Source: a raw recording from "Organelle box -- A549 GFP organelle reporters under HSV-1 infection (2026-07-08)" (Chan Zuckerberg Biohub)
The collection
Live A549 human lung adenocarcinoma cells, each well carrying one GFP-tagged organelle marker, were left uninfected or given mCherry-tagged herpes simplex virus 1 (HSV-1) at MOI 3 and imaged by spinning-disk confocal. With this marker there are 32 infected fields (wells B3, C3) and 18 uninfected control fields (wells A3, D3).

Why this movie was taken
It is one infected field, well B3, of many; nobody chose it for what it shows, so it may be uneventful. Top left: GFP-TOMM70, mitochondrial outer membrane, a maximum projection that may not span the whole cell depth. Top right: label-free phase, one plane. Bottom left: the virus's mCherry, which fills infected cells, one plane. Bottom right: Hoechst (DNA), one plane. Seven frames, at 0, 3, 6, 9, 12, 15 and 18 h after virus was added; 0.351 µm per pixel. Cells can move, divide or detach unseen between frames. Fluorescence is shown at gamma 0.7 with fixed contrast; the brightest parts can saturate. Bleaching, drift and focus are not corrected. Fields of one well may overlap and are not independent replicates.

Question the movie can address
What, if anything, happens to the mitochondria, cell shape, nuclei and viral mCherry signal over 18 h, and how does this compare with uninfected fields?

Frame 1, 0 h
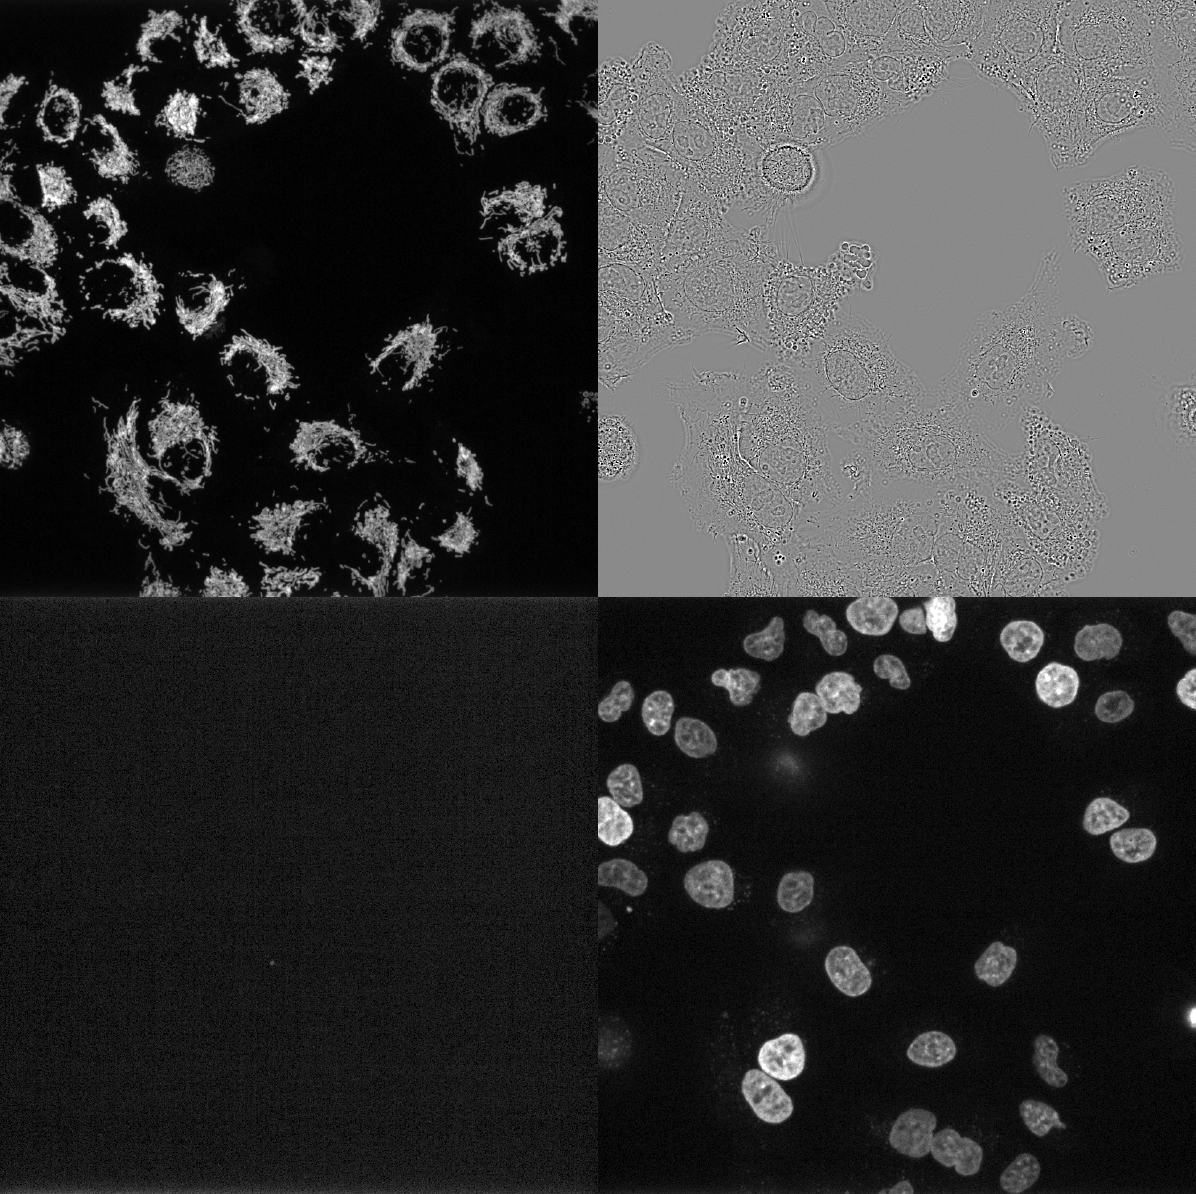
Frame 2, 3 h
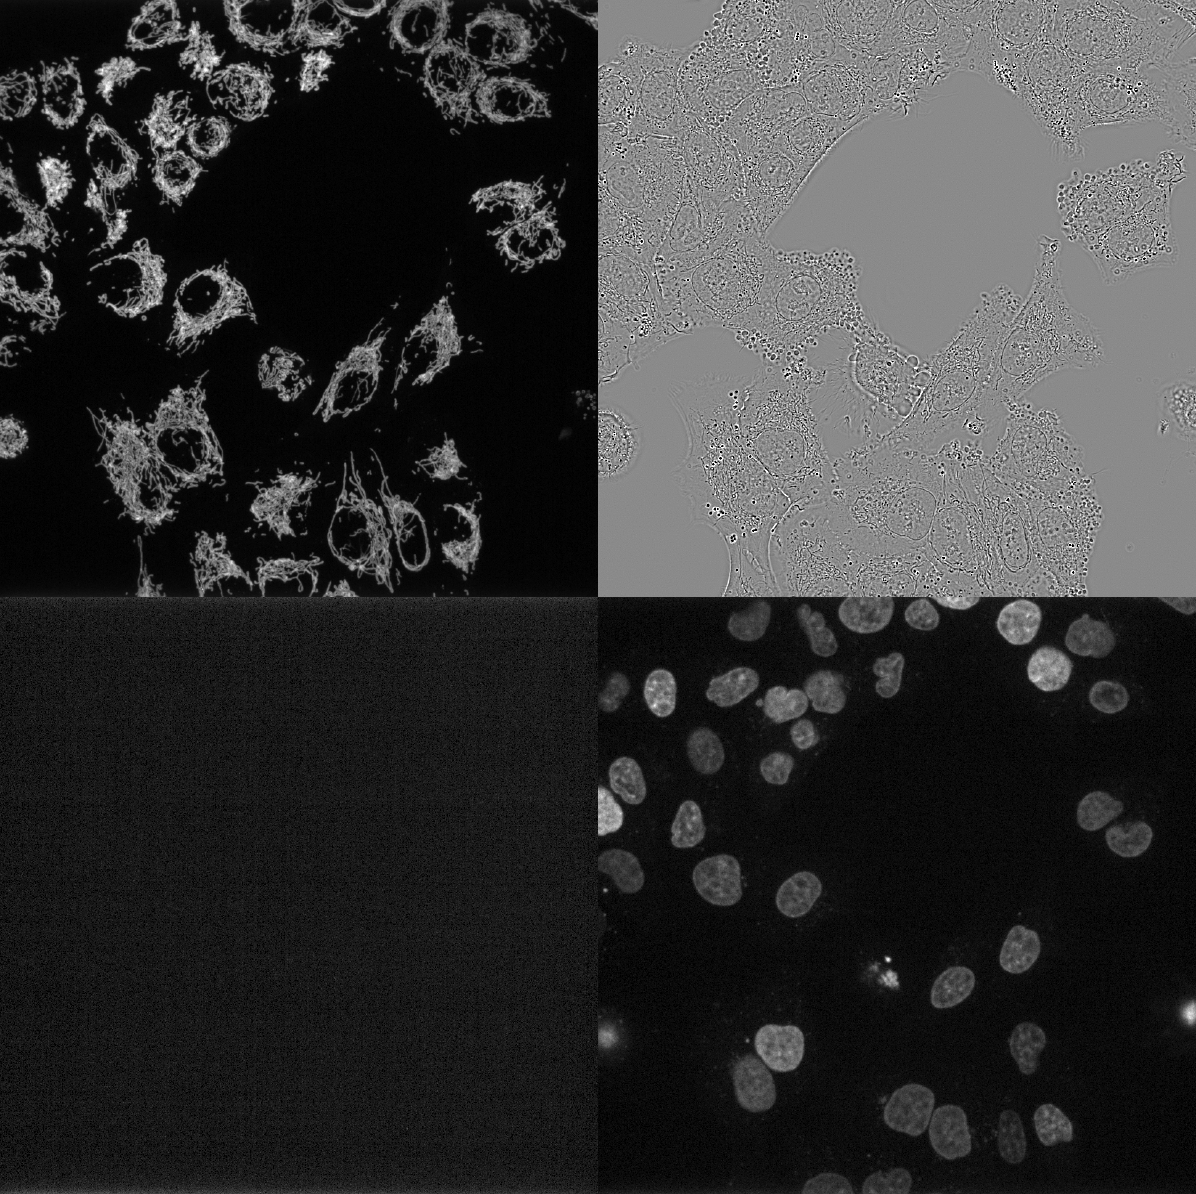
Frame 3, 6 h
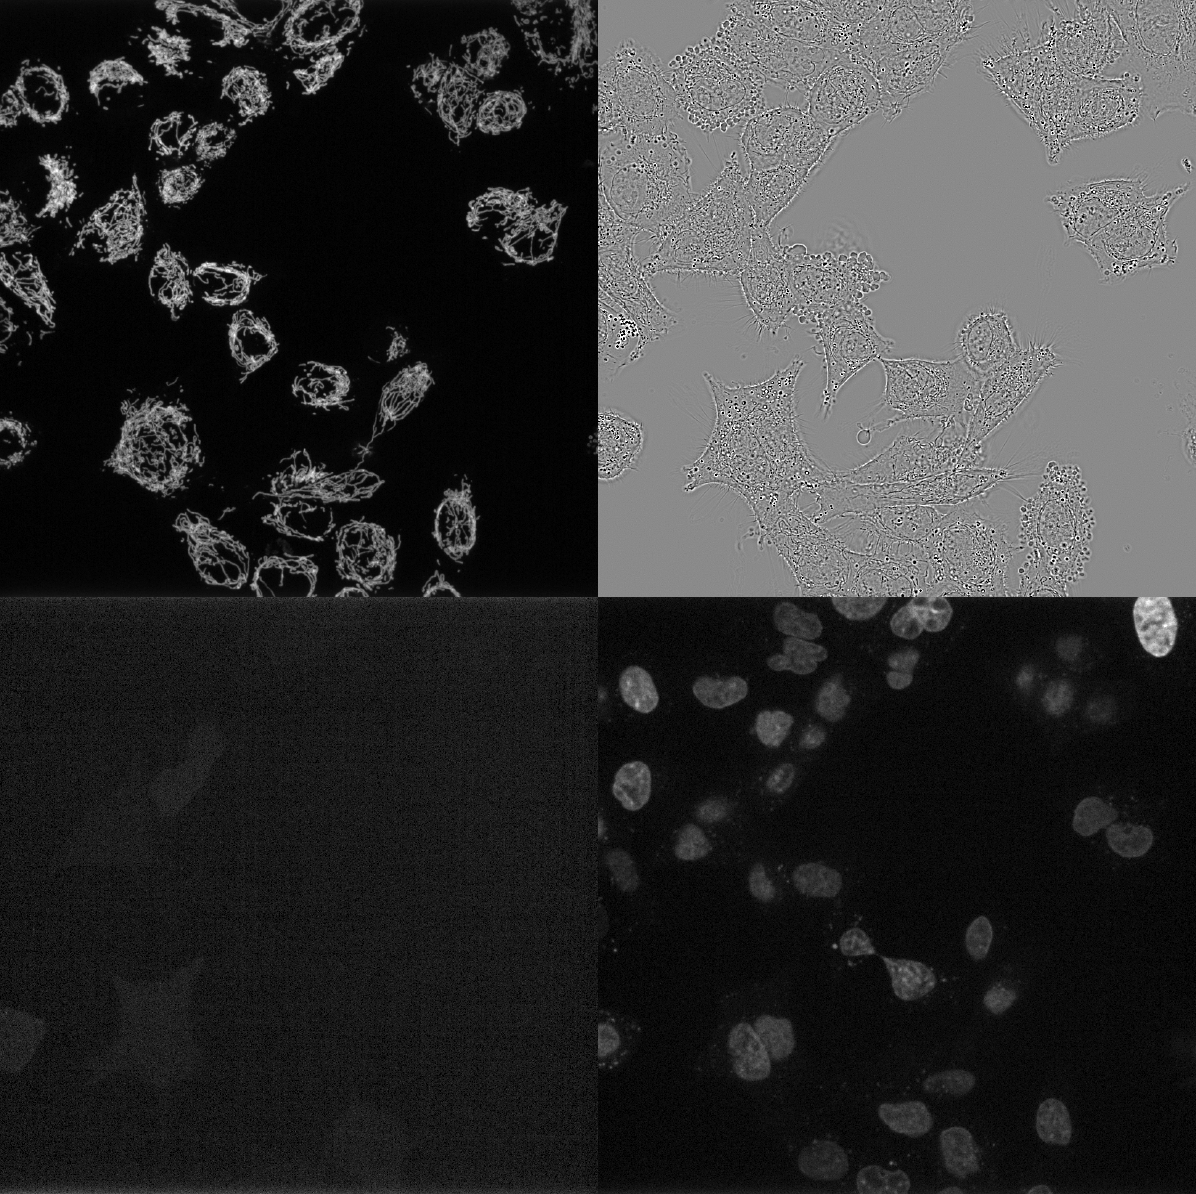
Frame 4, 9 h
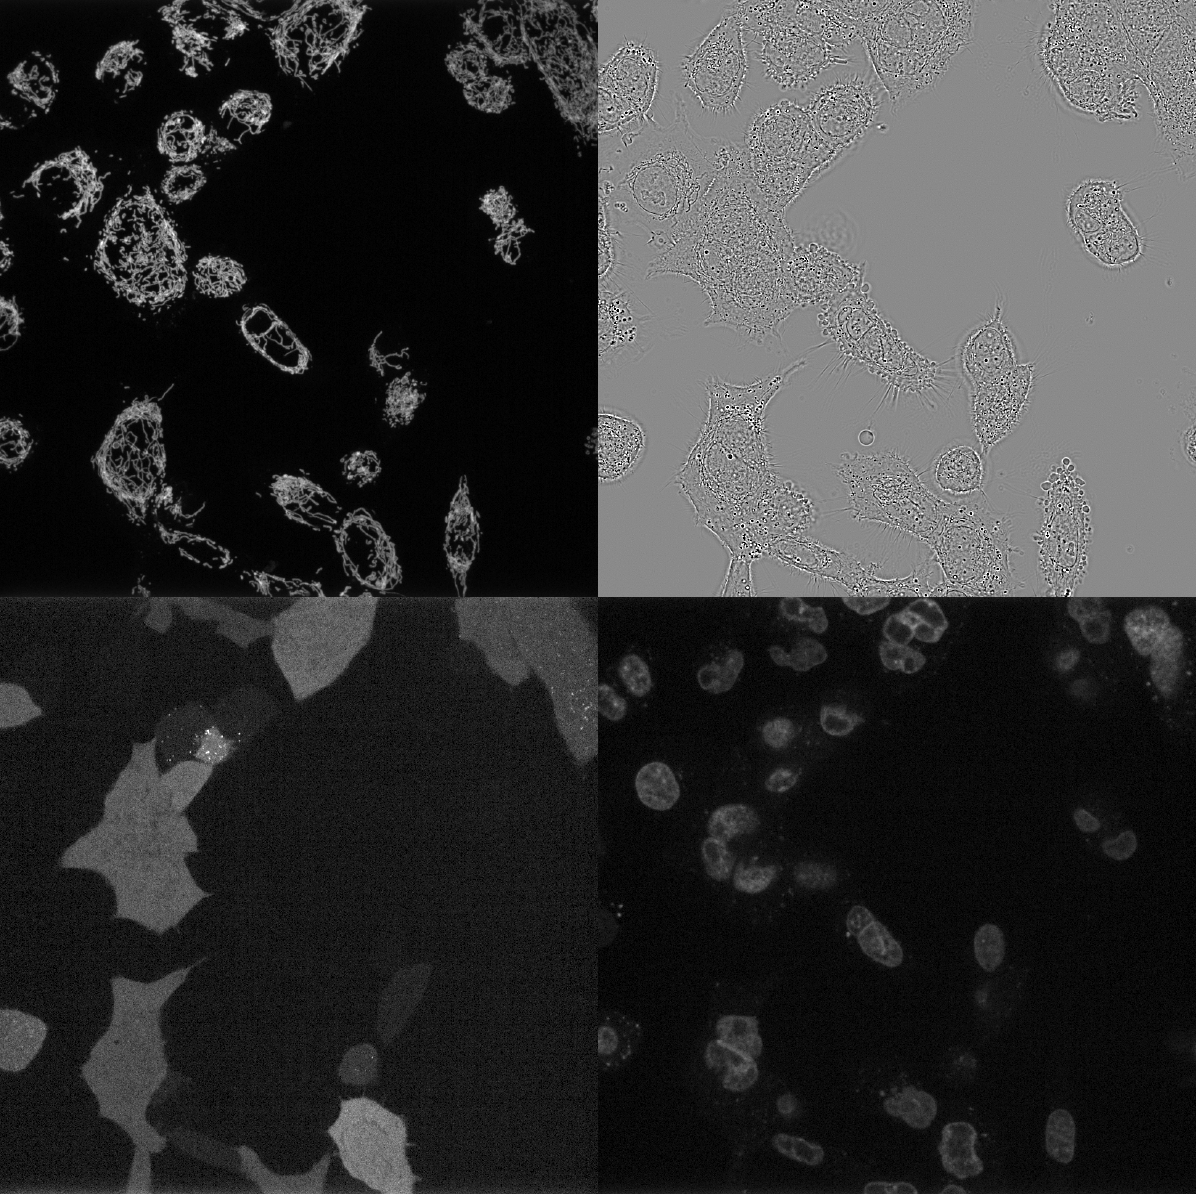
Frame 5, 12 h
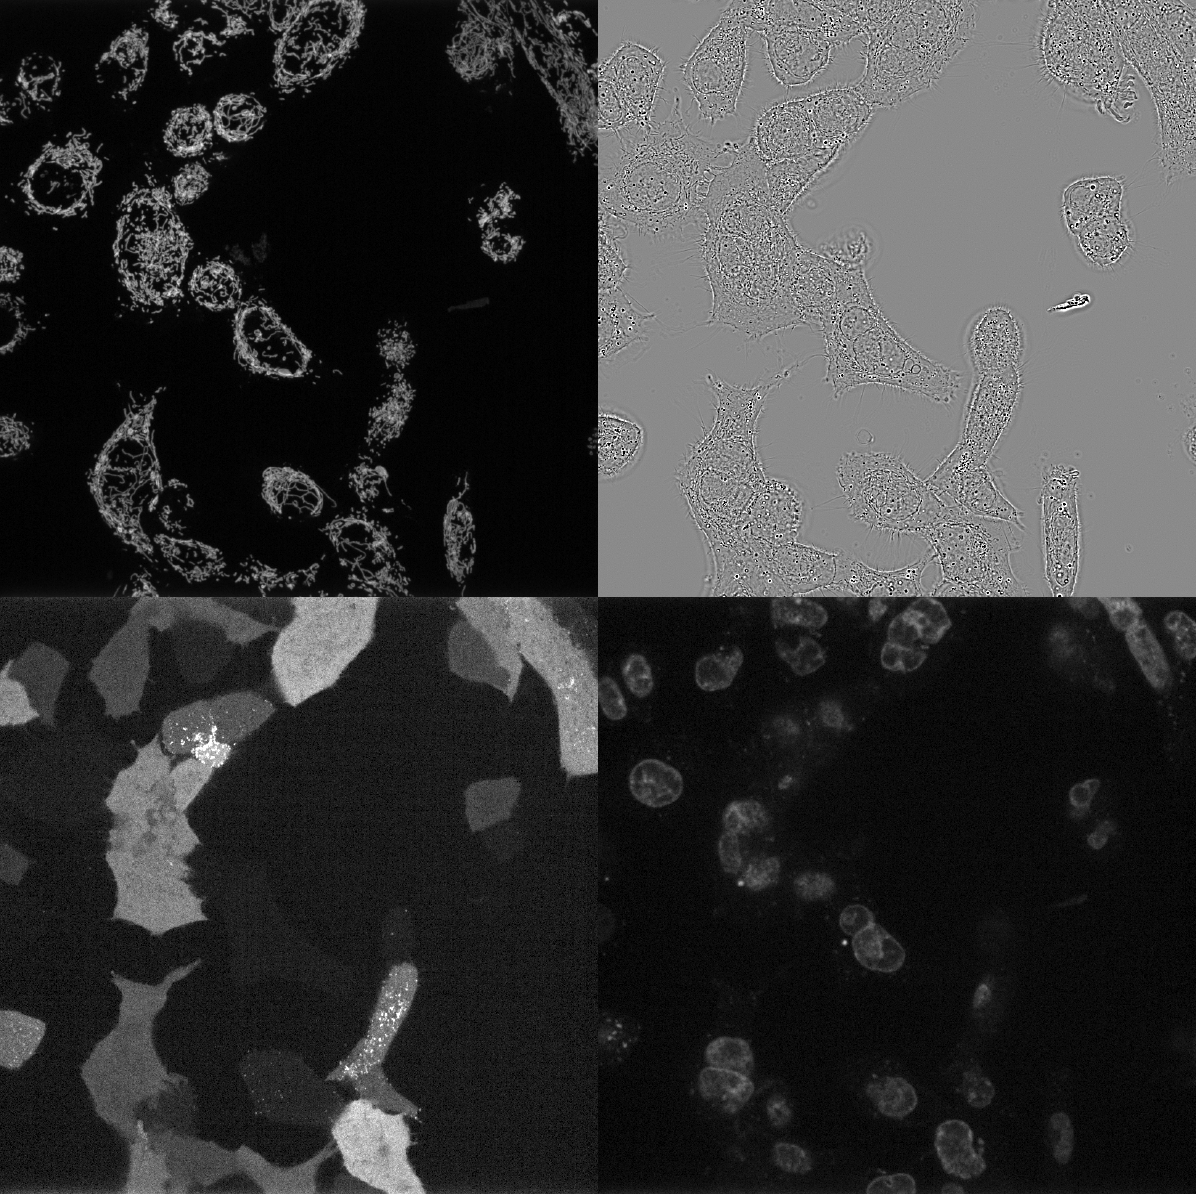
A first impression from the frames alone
Two-phase mitochondrial response: lengthening before any viral reporter, then fragmentation. Seen: GFP-TOMM70 changes from dense short rods at 0 h to long smooth tubules and perinuclear cages at 3-6 h, while mCherry is absent or barely present, then to short pieces by 15-18 h. The notes record network length rising about 45% by 3 h and falling about 45% after 6 h, against at most 5% early and 1-19% late in four control fields. Known: elongation and fragmentation have each been reported in HSV-1 infection. Inference: one field may link them in sequence, with an early stress- or entry-driven hyperfusion giving way to fission. The change of inoculum medium could explain the first phase, and cell rounding or a changed projection depth could alter measured length.

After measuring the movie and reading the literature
Herpes-infected cells' mitochondria lengthen, then become short and disordered
In three of three filmed fields of lung cells given herpes simplex virus, and in none of three uninfected fields, mitochondria were longer at 6 hours, while the virus's red marker was barely visible, and shorter and randomly oriented by 18 hours; the cause is untested.

The decisive tests could not be run: no mock inoculum, inactivated virus, tracked cells or full-depth stacks are available. What follows establishes a sequence of shapes, not its cause.

In 3 of 3 HSV-1 fields (two wells) and 0 of 3 uninfected fields (two wells), mitochondria changed shape twice. Crowded short rods at 0 h became long smooth tubules and perinuclear cages by 6 h, then short, curled, scattered pieces by 18 h.

Lengthening is measurable. Free ends per skeleton length fell from 12.0 to 8.3, 10.0 to 8.9 and 11.0 to 8.8 while controls stayed level. About half of cell-sized regions (47-55%) passed a mark reached by 5-19% in controls, so 'most cells' is too strong. At 3 h it was clear in 2 of 3 fields. Viral mCherry was not above background at 3 h, faint at 6 h and strong at 9 h; unseen viral gene expression could already be under way.

The later phase is less simple than fragmentation. Local alignment fell in 3 of 3 infected fields to 0.31-0.33, against 0.37-0.38 in controls, at matched density too. Connected size returned to about its start in two fields and below it in one. But free ends did not return to control levels, and isolated pieces showed no change. Fission is inferred, not shown.

Projection and image quality are unlikely sources. Simulated dimming, blur and extra overlap all raise free ends, the opposite of the early change, and do not produce the late loss of alignment. True imaging depth and cell rounding remain uncontrolled.

At 9 h, reporter-low regions (22) still had the longer, more aligned form and reporter-high regions (42) did not (stratified p=0.0003 and 0.003). This fits loss accompanying infection progress. It was significant for ends in two fields and absent in the main one, and at 12 h only alignment differed, not after adjustment.

The nearest paper opened, PMC11045090, reports elongation at 4 hpi, rising at 8-12 hpi, and cites fragmentation after 18 hpi. PMC9262197 and PMC7948757 report elongated networks; PMC8609356 reports fragmentation at 18 h. What remains new is both phases in the same live fields, with lengthening before clear reporter and loss beginning by 9-12 h: a faster case of a known kind, possibly partly due to medium change.

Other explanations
1. Inoculum, medium or serum change causes the early phase: about 35%. For: it precedes visible reporter; the record gives no mock-inoculum detail. Against: controls are flat at 3-6 h, but may not have been mock-treated. Untested.
2. Projection, overlap or density: about 10% as main cause. Max-combining a frame with a shifted copy raises ends by 0.3 to 2.6 and hardly moves coherence; thus deeper overlap does not mimic either phase. Thinner overlap as cells contract could help: combined area in main is 0.40, 0.43, 0.35, 0.30 at 0-9 h, but area had not fallen at 3 h. Real depth is untestable.
3. Bleaching, saturation, focus: about 5%. Dimming shifts ends +0.5 to +0.7. Blur raises ends and coherence, opposite to early ends and late coherence; it does lengthen traces.
4. Culture ageing: about 5%; controls change far less.
5. Late phase is disorder from rounding or microtubule loss without fission: about 40%; ends and length do not show breakage beyond controls.

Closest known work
Nearest: PMC11045090 (opened, keyword passages). HSV-1 in MEF cells: elongated mitochondria at 4 hpi and more at 8 hpi by cryo-SXT; 2.0 to 2.8-2.9 um at 8-12 hpi by SBF-SEM; perinuclear relocation. Its discussion, citing others, places fragmentation after 18 hpi. Same order of events. Differs: different cell type, prepared samples rather than the same live fields, no reporter timing, later shortening. Its Fig 2 and S3 captions/text indicate elongation is plotted.
PMC9262197 (opened, passages): U2OS, 9 hpi, elongated and branched at early and late stages; no late loss.
PMC7948757 (opened, passages): HFF, TOM20; separate organelles at stage 1 become networks at stage 4, the late gC stage; here lengthening is early and then lost.
PMC8609356 (opened, passages): THP-1 at 18 h, fragmentation versus heat-inactivated virus; discusses opposite hyperfusion reports.
PMC13585023 (opened, passages): hTERT-HEL, OPA1 processing expected to impair fusion; no two-phase live sequence in passages read.
Left as new: both phases in the same live fields, with lengthening before clear reporter and loss starting by 9-12 h. Papers were read by passage, so an unread statement of this is possible.

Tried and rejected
Ends as a late-phase measure: kept in the report as evidence against full reversal (31-44% of infected regions still below the control mark at 18 h). Joined clumps may explain this, but that was not tested. Isolated-object length also misses the visible early lengthening, so its null is not evidence either way. Mean between-junction length was flat everywhere. Within-frame mCherry correlations were inconsistent, so a stratified and partial test was run: positive at 9 h, mixed at 12 h, null in main alone. Overlap and blur simulations did not reproduce the effects. A sixth movie, C3_9, was refused by the limit, as was a search for the earlier hyperfusion paper. The first reader's 45% late fall is from the peak, not below the start; 'most cells' was narrowed to about half of regions.

